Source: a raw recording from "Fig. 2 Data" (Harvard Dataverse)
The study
The authors measure how long fluorescent proteins take to mature in living cells. In this experiment three bacterial strains share one agarose microfluidic chip: mut1 and mut2 (inferred GFPmut1 and GFPmut2) and MG (inferred non-fluorescent MG1655 parent).

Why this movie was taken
It is one of 20 tracks cropped by the authors from five fields of one time-lapse, not chosen for any event. It shows live bacteria (E. coli, inferred) labelled mut2; promoter not recorded. The track is 100 µm long and 1.2 µm deep, with flow gutters at the ends (inferred). M9-based medium, logged 34.5 (°C inferred), 40x objective. Two panels show the same place and time: top, phase contrast (cells dark); bottom, GFP-channel fluorescence (brighter is more, including autofluorescence). 138 frames, one every 3 min (minutes inferred), 0 to 411 min; 0.099 µm per pixel. No stimulus or medium switch is recorded. Fluorescence is lightly smoothed and background-subtracted, with fixed contrast and no bleaching correction; uneven glow may remain. Loose cells outside the track may be another strain.

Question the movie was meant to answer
The record gives none for this track; in general, how do growth, division and GFP-channel signal of cells in the track behave over time?

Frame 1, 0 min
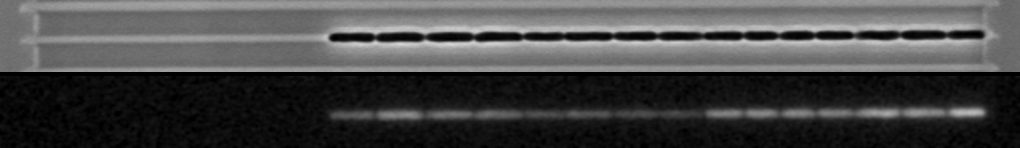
The system is a single-file population of rod-shaped bacteria, probably E. coli, confined in a narrow agarose track. Nutrients should reach the cells through the gel and from flow gutters at the track ends. Each rod normally lengthens by inserting new wall along its sides, then divides at mid-cell, so siblings stay neighbours and the row becomes a spatial record of ancestry. The strain, mut2, probably makes GFPmut2, which glows only after the folded protein forms and oxidises its chromophore. Brightness per cell therefore reflects synthesis and maturation set against dilution by growth, plus some autofluorescence and bleaching. With no recorded stimulus, the movie can follow how growth, division and signal behave under apparently steady conditions.

About fifteen cells, roughly 3.5 to 5 µm long, already fill some two-thirds of the track, packed end to end up to its right-hand mouth with empty space ahead of them on the left. The dense, evenly dark rods look intact, and their range of lengths fits an unsynchronised population, though one frame cannot show growth. GFP-channel signal is uneven: a run of about four dim cells in the middle abuts a brighter group toward the right-hand mouth. Such blocks probably reflect related cells sharing inherited GFP or expression state, which later divisions can test.

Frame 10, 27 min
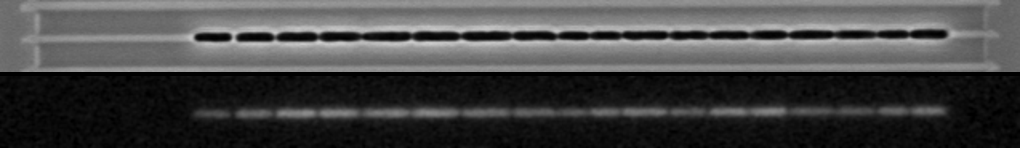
The population is growing exponentially while losing cells at one end. The eight cells nearest the empty side have given rise to 16, one division each, and the stretch they occupy has grown about 1.8-fold, a length-doubling time of roughly 30 min, consistent with well-fed cells. Divisions are staggered, and daughters stay adjacent.

The right-hand mouth is an exit: of the seven brighter cells there, only one lineage remains, now a sister pair. The rest left stepwise, at one lineage every 3–6 min. They were probably pushed out by growth behind them, since cells move faster the farther they lie from a nearly stationary point in the row, and no lysis is visible. The net rise is therefore only from 15 to 18 cells.

The bright–dim block pattern is also breaking down. One formerly dim mid-row cell brightened from about 9 min and divided into two bright daughters, while its neighbour's daughters stayed dim. This suggests a burst of GFP synthesis, delayed by maturation, with both daughters inheriting the protein. The surviving bright lineage faded, probably through dilution by growth, with bleaching possible.

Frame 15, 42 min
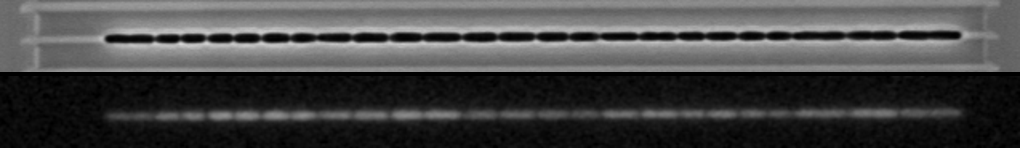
The row is growing by internal elongation that pushes cells outward both ways from a nearly stationary point just left of mid-row, toward the empty track and toward the exit. This supports growth-driven pushing as the cause of the continuing losses. Three cells left at the mouth, one at a time and apparently whole: the last two of the original bright end lineage, then one dim daughter. Gutter flow probably carried them off.

The 15 lineages that remain lengthened about 1.3-fold in 15 min, a doubling time near 35 min, similar to before. About nine divided, in a loose cluster that suggests shared birth times, giving roughly 24 cells. The leading cell has elongated without dividing.

Sisters inherit similar GFP concentration: two adjacent bright cells near the leading end gave four bright daughters, while the leader stays dim. The earlier burst pair is still brighter than the cells beside it, but it has faded by roughly 15% while lengthening by about a third. Synthesis and maturation in that pair therefore probably only partly offset dilution, so the burst was transient.

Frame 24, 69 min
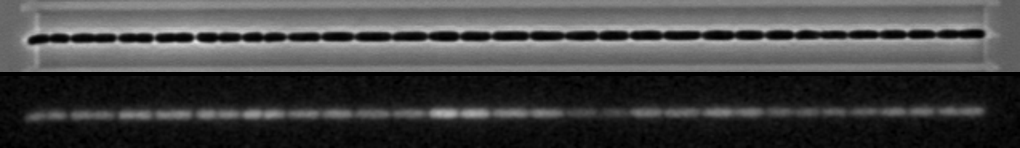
The track has filled from mouth to mouth, so growth is now being exported at both ends. The mid-row dim and bright lineages each lengthened about 1.9-fold in 27 min (doubling time near 29 min), and staggered divisions raised the row from about 24 to just over 30 cells. Growth is uneven, however: a few short, bright cells toward the left end lengthened only about 1.3- to 1.5-fold. The leader finally divided, then its daughters left one after the other, by 60 and by 66 min, so the formerly empty end is also an exit. The original exit still took most of the losses, about ten cells from seven lineages. Two cells lay detached across that mouth at 45 min, gone by 48, and at 66 min another intact, apparently dividing cell or sister pair lay there, gone by 69 min. That fits expulsion, probably with gutter flow, not lysis. Between about 45 and 57 min the stationary point lay far to the left, so nearly the whole row was moving toward the original exit.

The two bright mid-row sisters each divided: one daughter pair is now clearly the brightest in the row, while the cousin pair kept about its former level. Beside them, a dim cell produced two very dim daughters. GFP level is thus inherited but drifts, probably through uneven synthesis against dilution.

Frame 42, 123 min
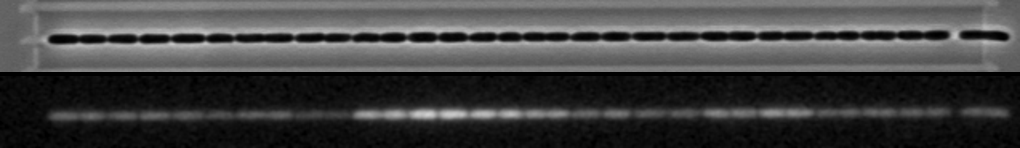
The row has reached a turnover steady state: growth keeps making cells and the mouths keep removing them. Total length stays near that of the track, while cell number swings with the division rounds, from just over 30 down to about 22 near 111 min and back to just over 30. The brightest pair at 69 min has become about eight adjacent bright cells, lengthening roughly 3.5-fold in 54 min (doubling time about 30 min). Two rounds of division, completed around 87–96 and 114–123 min, were fairly synchronous, probably because these close relatives share birth times. The clone spread almost equally both ways, so it sits near the point where growth-driven movement cancels; by its expansion, roughly eight or nine of the cells present at 69 min account for the whole current row. Cells left at both mouths; at 87 min an intact cell lay across the right gutter, probably just expelled.

The clone's GFP signal peaked around 78–108 min, then faded as it divided, most strongly toward its flanks, as expected if dilution now outpaces synthesis and maturation there. The cousin lineages diverged: one dimmed while the other stayed moderately bright, so inheritance preserves GFP level for only a few generations.

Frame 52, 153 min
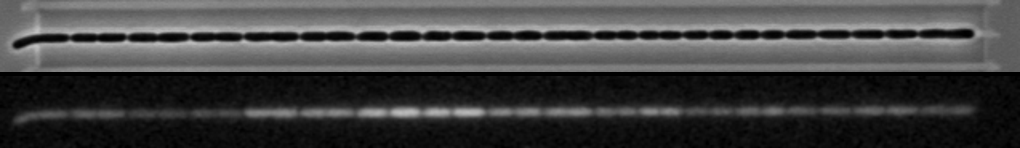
The row keeps growing exponentially and exporting the surplus, but its divisions have become loosely synchronous. After most cells divided around 123 min, they elongated with few divisions, and by 138 min the row held about 23 long cells. A wave of constriction and division, visible from 144 min, restored roughly 30 by 153 min. Track length thus fixes the total cell length, while number swings with the division cycle, probably because few recent ancestors founded the row.

The bright clone doubled in length in 30 min, again spreading evenly both ways, and now occupies nearly half the row. At the right mouth, the moderately bright pair lay across the gutter at 144 min and was gone by 147. At the left, about six cells left, and the leader now bends into the gutter, suggesting flow pulls on its free end.

The clone's two brightest cells became its four brightest, while its flanks faded: synthesis there probably comes closer to matching dilution. The adjacent very dim lineage stayed dim through another division.

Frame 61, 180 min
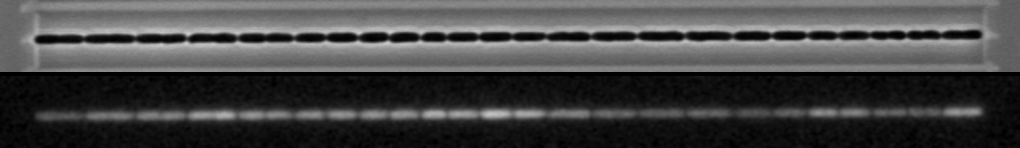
The row has completed another turn of its growth-and-export cycle. A block of eight bright cells, a quarter of the row at 153 min, now fills nearly half, a length-doubling time near 29 min, so growth there is undiminished. Growth differs between families, however: about six short cells farther right, mostly from the clone's dimmer flank and its neighbours, lengthened only about 1.4-fold (doubling time near 55 min). The bright-block cells elongated without clear division until about 168 min, then began dividing from about 171 min, roughly one doubling time after the last wave. Cell number fell from about 30 to 23, then rose to about 25; several outer cells are still long or constricting.

About six cells left at the left and eight at the right. The very dim lineage lost all but one cell at the left, while a detached pair lay across the right mouth at 156 min. The bright cell now at that mouth was pushed there as its dim neighbours left, and it also brightened by about half on the way while lengthening about 1.6-fold, so its GFP synthesis and maturation probably outpaced dilution. Position, rather than GFP level, seems to decide which lineages survive.

The four brightest cells faded toward their left flank, probably because dilution again exceeds synthesis and maturation.

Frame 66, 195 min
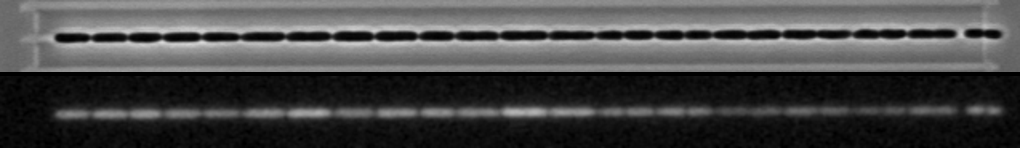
The division wave is now moving outward through the families while growth stays steady. The ten mid-row cells that had recently divided all elongated without dividing, together about 1.4-fold in 15 min (doubling time near 31 min). Meanwhile the four long, dimmer cells just beyond them toward the right mouth each split in two. Synchrony is therefore tightest among close relatives, and my row-wide "wave" was really a series of family waves. Cell number stays near 25 because these births offset export.

At the left, a constricted cell, then a sister pair, then a single cell left. At the right, four cells left, starting with the bright one. A constricting cell or fresh sister pair, one of the moderately bright relatives, now lies detached in that mouth, intact and still fluorescent, which again fits expulsion rather than lysis.

GFP level remains patchy. The brightest cell keeps its lead while growing, and a cell left of centre has come to outshine its neighbours, so its synthesis and maturation probably exceed dilution for now.

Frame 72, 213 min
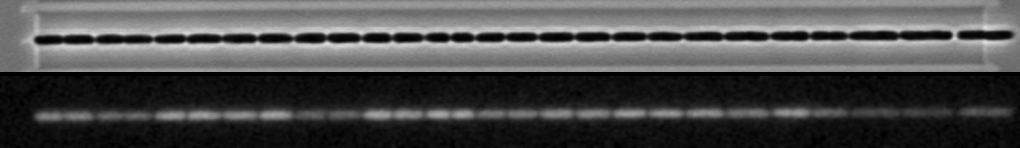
The mid-row family has completed its next division round while growth continues undiminished. All ten cells born in the last round split in two, mostly between about 198 and 213 min, roughly 30 min after their own births. Together they lengthened about 1.5-fold in 18 min (doubling time near 31 min). The seven remaining cousins toward the right mouth, which separated later, elongated without dividing, supporting family-based synchrony. The row now holds 27 cells despite export of three at the left and six at the right. At 198 min the left leader appears in phase but not in the GFP exposure, so it was probably swept off between exposures, not suddenly emptied of GFP.

The former brightest cell lost its lead as dilution probably overtook synthesis. Left of centre, the bright cell passed its signal to both daughters, and dim cells likewise gave dim pairs. One undivided cousin brightened while its sister did not, suggesting that synthesis can diverge within a generation.

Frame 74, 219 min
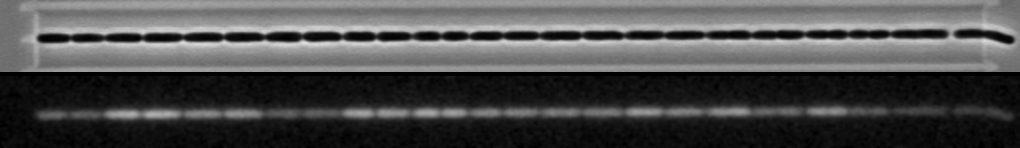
Growth keeps refilling the track as its end cells are lost, and the right-hand cousins have now started the division round their mid-row relatives completed by 213 min. Three of the six cousins still in the row, all undivided at 213 min, constrict at mid-cell by 219 min. Their lag supports family-based timing, although complete separation is not certain.

By 216 min a sister pair had left the left mouth and one long cell the right, cutting the row from 27 to 24 cells and briefly clearing both ends. The 24 kept lengthening, together about 1.13-fold in 6 min (doubling time near 34 min), and moved outward from a nearly stationary mid-row point. Growth therefore closed both gaps within 3 min, and the right leader now bends into the gutter, probably under flow.

The dimmer left end reflects loss of the brighter pair, which exposed a dim pair, not loss of GFP. The bright cousin keeps its signal while constricting.

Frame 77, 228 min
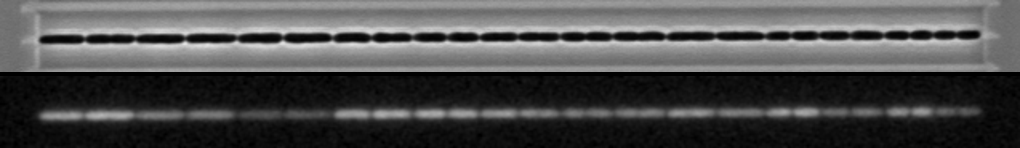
The right-hand cousins have now completed their delayed division round, even as export trims both ends. The two outermost left as long cells, one by 222 and the other by 225 min, while the four still in the track constricted and by 228 min form four sister pairs. At the left, the dim pair went one cell at a time. Four births thus exactly replace four losses, and the row stays at 24.

The 20 surviving lineages lengthened together about 1.2-fold in 9 min (doubling time near 34 min), steadily across the interval. Growth refilled the gaps at both mouths within 3 min, again pushing outward from a point left of centre.

Two brighter cousins each gave bright pairs and two dimmer ones dim pairs, consistent with division sharing cytoplasmic GFP equally. The left end looks brighter because export exposed an already bright pair, not because expression switched on. The mid-row cells are mostly elongating; one shows a shallow waist, perhaps opening their next round.

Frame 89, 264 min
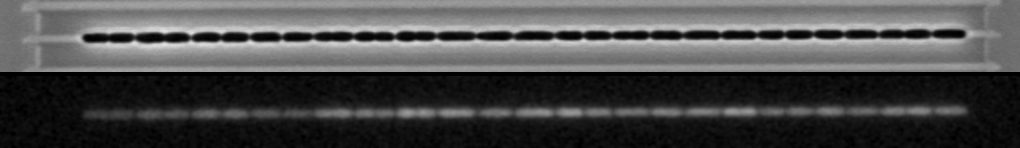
The row turned over more than half its families in 36 min, with its overall growth little changed (doubling time near 34 min). Families differ, though. The very dim left-of-centre pair lengthened about 2.4-fold (doubling time near 28 min) and divided twice, around 234–240 and again around 258–264 min, giving eight cells. Several brighter mid-row families lengthened only about 1.7- to 1.9-fold. The dim pair's immediate brighter neighbours matched the first round, but the second looks less complete there.

Cells moved outward from a point just right of the dim pair, so roughly ten of the 24 cells at 228 min now account for the whole row of about 27. The four left-hand cells and their daughters left in turn, apparently intact. All four cousin pairs at the right had left by 252 min. The latest left-hand losses outran refilling, leaving about one cell length empty at that mouth.

Export of brighter families has put the dim family at the left edge. Mid-row signal has also faded and evened out, probably because dilution exceeds GFP synthesis and maturation. The dim family's weak signal through both rounds extends its inheritance, with slight differences now emerging among its pairs.

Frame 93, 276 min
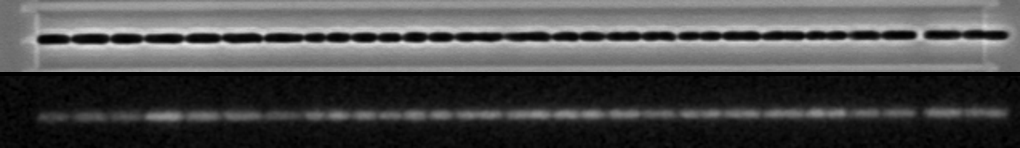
The division round that began in the dim family runs through the rest of the row, while growth has become uneven. The dim family's seven survivors elongated about 1.3-fold in 12 min without dividing (doubling time near 32 min), but the families in the right half lengthened only about 1.2-fold (doubling time near 46 min), so the row as a whole slowed somewhat. A shared change in medium or temperature should slow the left side too, so this probably reflects the state or ancestry of those families. Beside the dim family, three cells constricted at 264 min became six clearly separate daughters by about 270 min, completing that round there. Several cells farther right then divided or constricted, raising the row to about 30.

Growth refilled the gap at the left mouth by 276 min, despite one cell leaving there by 273 min. At the right, three cells left one per frame until 273 min. By 276 min the outermost two have pulled away, intact and fluorescent, with the leader across the mouth; gutter flow probably drew them off faster than growth could follow.

One dim-family cell brightened by nearly half while lengthening, so GFP synthesis and maturation probably now outpace dilution. Its adjacent sister rose only slightly, so that family's inherited dimness is reversible, at first in one cell.

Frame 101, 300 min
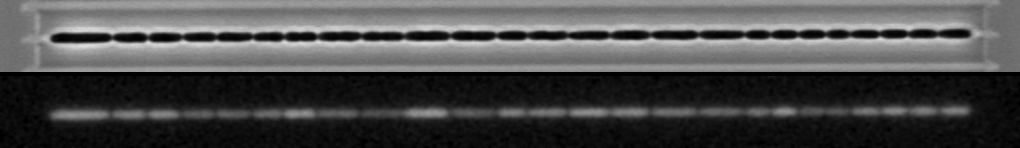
The row keeps growing and exporting cells, but one left-hand cell shows that elongation and division can separate. It is the sister of the dim-family cell that brightened first. It and its two right-hand neighbours together lengthened about 1.7-fold in 24 min (doubling time near 32 min). Both neighbours divided by about 291 min; it reached nearly 6 µm without a clear constriction, so its septum is probably just late.

The brightened dim-family cell divided by about 288 min into two equally bright daughters, so its gain was inherited. Both had gone from the left mouth by 300 min, after three dim cells: brightness gave no protection from export. Their long aunt has now risen to about the same level, and both neighbouring families also brightened. The brighter left end therefore reflects both which cells are exposed there and a real, staggered rise within related cells. About ten cells left at the right, lowering the row to about 25.

Near the stationary point, left of centre, a short newborn cell has nearly doubled in length while brightening by about a quarter, so its GFP synthesis and maturation probably exceed dilution. Its neighbours on both sides started only slightly dimmer but faded by about a third as they elongated, close to what dilution alone would give. Synthesis thus diverges cell by cell.

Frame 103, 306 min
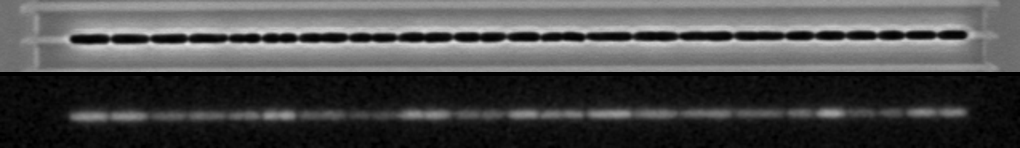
The row keeps growing, but export briefly outpaces refilling, and a new division round is opening near the stationary point. The long left-hand leader left by 303 min, with no division seen first, so my guess that its septum was merely late stays untested. At the right, one cell left by 303 min. The next had by then pulled slightly away and was gone by 306, again suggesting that flow removes end cells singly. That leaves 22 lineages from 25 cells.

Those 22 lengthened together about 1.13-fold in 6 min (doubling time near 34 min), steadily, pushing outward both ways. About half the left gap remains, since replacing a 6 µm cell takes longer than one frame.

The cell that had brightened left of centre now constricts into two similarly bright halves, and its dim neighbours on both sides constrict too; complete separation is uncertain. Division timing here thus appears independent of GFP level. Its signal is no longer rising, so dilution has probably caught up with synthesis and maturation.

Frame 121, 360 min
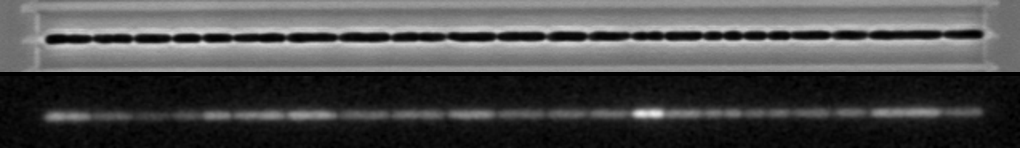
The row has replaced most of its families again, and one mid-row cell has switched to much stronger GFP output. The constrictions at 306 min became separate daughters by 315 min, resolving that uncertainty. The six central families lengthened about 3-fold in 54 min (doubling time near 34 min); with parts of the two flanking families, they now account for the whole row of about 24. That average hides a sharp difference. The families just left of the bright cell lengthened about 3.2- to 3.9-fold, while the bright cell's own family and the next short cells to its right lengthened only about 2-fold (doubling time near 55 min). Left-of-centre relatives divided again around 327–339 min and are now long, while the slow cells just right of the bright cell divided later, by about 351 min, and at a smaller size.

The bright cell's mother gave two similar daughters by about 333 min. From about 345 min one brightened sharply, by half in 12 min, while its sister faded, and it now shows two equally bright halves. The close relative GFPmut3 matures in about 5 min in E. coli (PMC3796512), and GFPmut2 is probably similarly fast, so this probably reflects a recent synthesis burst. Its family was already growing slowly for at least half an hour before the burst.

At 351 min two intact, fluorescent cells lay detached at the right mouth, gone by 360. The brightest cell of 306 min had left by 324.

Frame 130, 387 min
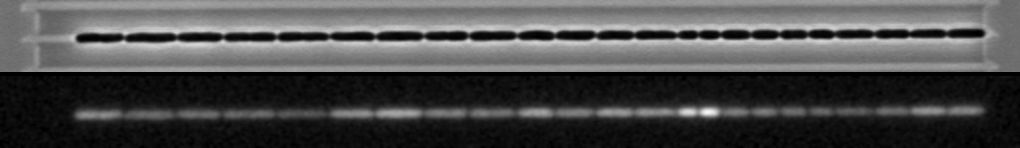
The row keeps growing overall, but its brightest cells are still growing slowly, as their family was before it brightened. The bright halves, probably a sister pair, lengthened together only about 1.3-fold in 27 min and reach roughly 2 µm each. The six families to their left lengthened about 1.9-fold (doubling time near 29 min). The short cells just right of the pair are intermediate, near 1.5-fold. Slow growth means slow dilution, which probably helps this pair hold the signal made in its earlier burst. Because the slow growth came before the rise and is shared by dimmer neighbours, high GFP is probably not its cause; damage, ancestry or another inherited state could be.

The long left-of-centre relatives divided together by about 366–369 min, roughly 30 min after their previous round, then elongated without clear division.

About nine cells left at the left, leaving a gap of about one cell length, and five or six at the right. Outer cells separated, intact and fluorescent, at both mouths at 366 min, again suggesting flow. Export lowered the row to about 23.

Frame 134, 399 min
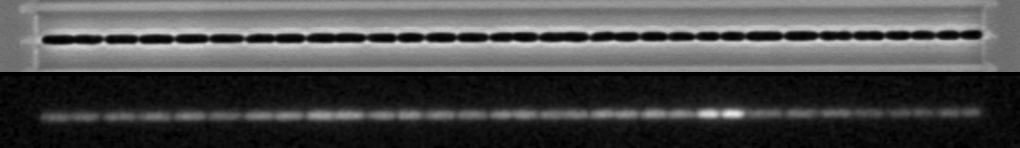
The row is growing steadily and has entered another division round. From about 393 min the lineages left of the bright pair, some of which last divided around 366–369 min, split one after another. Births outnumber losses, so the 19 surviving lineages now form about 28 cells, although those near the stationary point, just left of the bright pair, are mostly still constricting. The 11 lineages left of the pair lengthened together about 1.3-fold in 12 min (doubling time near 32 min).

Two whole cells left each mouth, and growth closed the gaps, including simultaneous ones at 396 min, within 3 min. Three were relatively bright, so the dimmer ends mainly reflect which cells were exported.

The bright pair has separated but lengthened only about 1.16-fold (doubling time near 55 min), and its right-hand neighbours only about 1.2-fold, so this slow patch of the row persists. The pair lost little brightness while growing, so slow dilution alone does not sustain its signal; GFP synthesis and maturation probably nearly match dilution.

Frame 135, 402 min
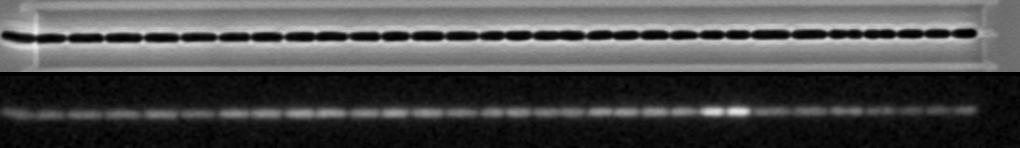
Growth keeps driving the row outward, and in this interval it has pushed a whole cell through the left mouth before flow removed it. The leader now lies across the gutter, intact and fluorescent, its tip slightly bent as if flow is pulling on its free end. No cell is missing behind it: the lineages left of the bright pair all remain and lengthened together about 1.07-fold in 3 min (doubling time near 31 min).

Cells moved almost nothing just left of the bright pair, then progressively farther with distance, reaching about 4 µm at the left end. Such a smooth gradient fits similar elongation all along the row, with each cell adding its own push. The right side has fewer cells pushing, and after one end cell left there, growth has nearly refilled its place.

Waists deepen in a cell near the stationary point and another toward the right mouth, so the division round continues. The bright pair holds its lead, with no clear GFP change.

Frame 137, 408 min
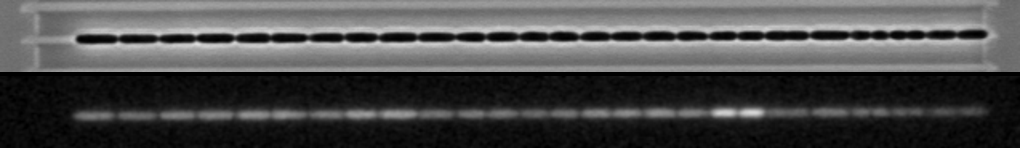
Export at the left mouth has outrun growth, so the row stops about one cell length (4 µm) short of the gutter. The leader that lay across the mouth at 402 min and the two cells behind it had gone by 405 min, and a fourth left by 408. Growth alone should have carried the third and fourth only to the opening, still mostly inside the track. Flow therefore probably draws cells out before growth has pushed them through, rather than only sweeping away those already expelled, as at 402 min. At the right, one cell left by 405 and growth refilled its place by 408.

The 28 remaining cells lengthened together about 1.13-fold in 6 min (doubling time near 34 min), so the gap reflects faster removal, not slower growth. The waists near the stationary point and toward the right mouth now look like cell boundaries, and the long cell right of the bright pair is beginning to constrict. The pair keeps its GFP lead; it lengthened only about 1.08-fold, which fits its continuing slow growth, although six minutes alone would be too short to show it.

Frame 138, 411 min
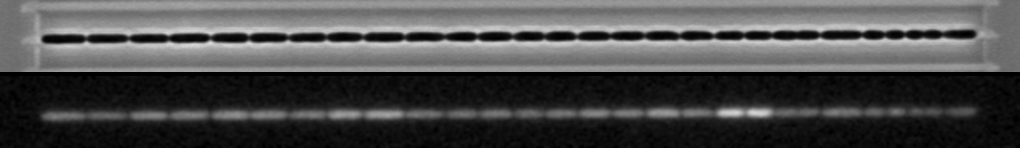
Growth has almost refilled the left gap in one frame interval, supporting my view that it came from a burst of removal rather than slower growth. No cell left there: all 18 lineages left of the bright pair remain and lengthened together about 1.06-fold in 3 min (doubling time near 35 min). Their summed elongation carried the leader about 3.3 µm, leaving less than 1 µm to the mouth.

At the right, the end cell left and growth has not quite replaced it. Pushing alone should have left that cell across the mouth, so gutter flow probably completed the exit. Cells now move least about three cells left of the bright pair, slightly farther left than I placed it at 402 min.

The row holds about 27 cells; the long one right of the pair keeps a waist but is not clearly separated. The pair remains brightest and GFP levels are otherwise little changed, so the movie ends with growth and export still continuing.

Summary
The cells form a single-file population that converts steady overall growth into outward movement. Each rod elongates and divides, its neighbours are pushed apart from a nearly stationary region within the row, and end cells leave at both mouths, probably helped by gutter flow. About fifteen cells occupied two-thirds of the track at 0 min, and the row filled it by about 60 min. After that, growth was balanced by export, with temporary gaps when removal was faster. Cell number swung between roughly 22 and just over 30 as related families divided in loose synchrony, often about 30 min apart. Interior families repeatedly replaced outer ones, and some families grew much more slowly than their neighbours.

GFP signal passed to daughters but drifted over a few generations. One mid-row family peaked around 78–108 min and then faded unevenly, probably as dilution outpaced synthesis and maturation. A dim family persisted from 228 to 264 min before one member brightened by 276 min and its sister by 300 min. One cell brightened sharply from about 345 min, and its two descendants stayed brightest to 411 min. Growth and export were still continuing at the end.

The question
The movie answers it clearly for growth and division, but only partly for GFP. The row as a whole doubled in length in about 31–35 min for most of the movie, slowing to about 36–38 min at 264–300 min. About half of the lineages doubled in 28–35 min, while roughly one in eight took longer than 45 min. Births were staggered between families but clustered within them. The frames at 0, 153, 228 and 411 min show filling and turnover; 195–228 min best shows family timing. GFP level is similar in sisters yet diverges within a few generations (0, 153, 228 and 360 min). Changes in end brightness often, but not always, reflect which cells were exported. Average signal did not decline over the movie, so bleaching is unlikely to dominate, and non-fluorescent parent cells on the same chip give only about a sixth of this signal. Because synthesis, maturation and dilution all contribute, and synthesis was never blocked here, the movie gives no maturation time.

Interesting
First, slow growth runs in families. The bright pair lengthened about 1.7-fold from 360 to 411 min without a clear further division, while families to its left grew nearly threefold. Its family was already slow at 306–342 min, before it brightened, and dimmer neighbours were slow too. Other slow families appeared around 150–180 and 230–300 min, and overall GFP level did not predict growth. High GFP is therefore probably not the cause. The inheritance is fairly sure, the mechanism is not: in E. coli, divisions can yield a slower-growing daughter that carries more aggregated protein (PMC11578582), but an inherited metabolic state or stress could also do it. Tests: track growth and total GFP with pole age, with a second reporter and an aggregate marker.

Second, dim and bright states last a few generations and reverse, which could reflect promoter noise or, if the gene is plasmid-borne, copy number. The sharpest rise, by half in 12 min, looks like a burst of synthesis in one of two sisters. The pattern is fairly sure, the mechanism unknown. Test: two-colour reporters, chromosomal versus plasmid.

Third, position appears to decide which lineages survive, so a few central ancestors replace everyone and may create the division synchrony. I am confident about position, less so about synchrony. Test: compare all 20 tracks with a neutral pushing model, and vary gutter flow.

